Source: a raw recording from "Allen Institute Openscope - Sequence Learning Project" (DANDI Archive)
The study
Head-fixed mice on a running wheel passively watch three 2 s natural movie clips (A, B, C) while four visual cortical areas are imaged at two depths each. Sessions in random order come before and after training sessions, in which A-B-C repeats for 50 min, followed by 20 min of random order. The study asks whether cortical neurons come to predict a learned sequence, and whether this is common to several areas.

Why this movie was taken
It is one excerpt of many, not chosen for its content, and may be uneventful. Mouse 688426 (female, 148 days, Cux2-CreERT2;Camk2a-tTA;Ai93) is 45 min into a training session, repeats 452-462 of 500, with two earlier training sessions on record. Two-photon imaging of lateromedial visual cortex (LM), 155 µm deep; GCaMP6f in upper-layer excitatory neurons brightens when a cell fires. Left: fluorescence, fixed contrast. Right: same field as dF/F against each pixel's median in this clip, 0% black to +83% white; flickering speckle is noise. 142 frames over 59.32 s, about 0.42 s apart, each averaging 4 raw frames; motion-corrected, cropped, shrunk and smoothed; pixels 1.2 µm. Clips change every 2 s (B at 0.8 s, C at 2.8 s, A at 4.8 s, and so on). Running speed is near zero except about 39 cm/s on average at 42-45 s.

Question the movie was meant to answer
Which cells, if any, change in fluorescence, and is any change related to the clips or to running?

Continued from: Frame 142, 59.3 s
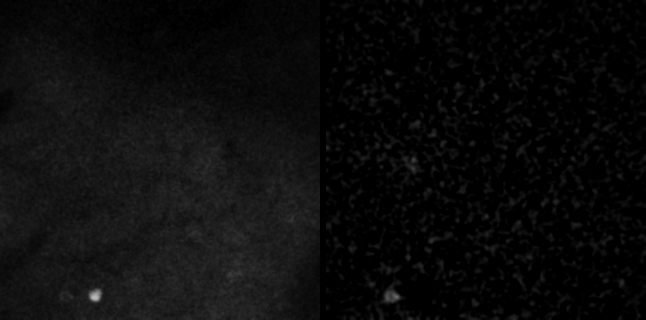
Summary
Upper-layer LM excitatory neurons fire sparsely, and GCaMP6f reports mainly their bursts. Most cells stay near baseline, while a few flare and clear their calcium over about one to several seconds, and several of these fire more than once. One dark-centred neuron bursts in C (3.8 s), weakly in A (6.3 s), in B (37.4-37.9 s) and most powerfully from late A into B (48.4 s), staying bright for over 4 s. A compact neuron flares in B (13.9 and 37.0 s) and in C (22.3 and 57.6 s). Others flare strongly only once: at 3.4 and 9.3 s early in C, at 21.0 s around the B-to-C switch, and in a group of four at 57.6 s.

The persistently bright neuron bursts repeatedly: in A (5.9, 17.7, 23.1-24.4 and 53.4-54.3 s), B (14.3, 37.4 and 50.5 s) and C (16.0 and 33.2-33.7 s). Its strongest bursts light long dendrites, probably through back-propagating spikes, and the dendritic signal is lost before the somatic signal. Running at 42-45 s brings only weak activity. By 59.3 s the population is nearly silent again.

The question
The movie answers partly. It clearly shows which cells change: the persistently bright neuron, the dark-centred cell, the compact cell, the B-to-C cell (21.0 s), the group at 57.6 s and several brief responders. No visible response recurs on every repeat of a clip. The three cells that fire most often each do so in at least two clips, and averaging over the ten cycles gives none of them a preferred phase beyond chance. The 21.0 s burst has no counterpart at 26.9 or 38.8 s. Running has no clear link: weak somatic signals at 42.9-44.2 s resemble those at rest, and one bout cannot settle it. Ten cycles, without random-order comparison, cannot test learned prediction.

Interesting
First, the persistently bright neuron has a filled soma whose centre lags its rim and which fades over seconds. This could mean indicator in the nucleus, strong calcium buffering, or a stressed cell; nucleus-filled GCaMP neurons can respond abnormally (PMC9699699). A recording of this area two days earlier shows a similarly bright cell in a matching place, so the state probably lasts. I am fairly sure of the pattern, much less of its cause. A nuclear marker, targeted recording of its spikes and tracking across sessions would help.

Second, this neuron's dendrites lose their signal before its soma after every large burst (for example 33.7-34.5 s and 37.4-39.1 s). Faster clearance or smaller distal calcium entry could each explain it. I am confident of the order, though noise hides weak distal signal. Faster imaging of soma and dendrites after known spike counts could separate these.

Third, some neurons become active together more than once. The compact cell and a neighbour light together at 13.9 and 57.6 s, and three of the compact cell's four flares (13.9, 22.3, 37.0 s) come within about a second before or at the start of a burst in the persistently bright neuron. They may form an ensemble with shared input or reflect a passing network or arousal state; I noticed this only after looking, so chance remains plausible. Full-session correlations against time-shuffled activity, with pupil tracking and repeats in darkness, would test it.

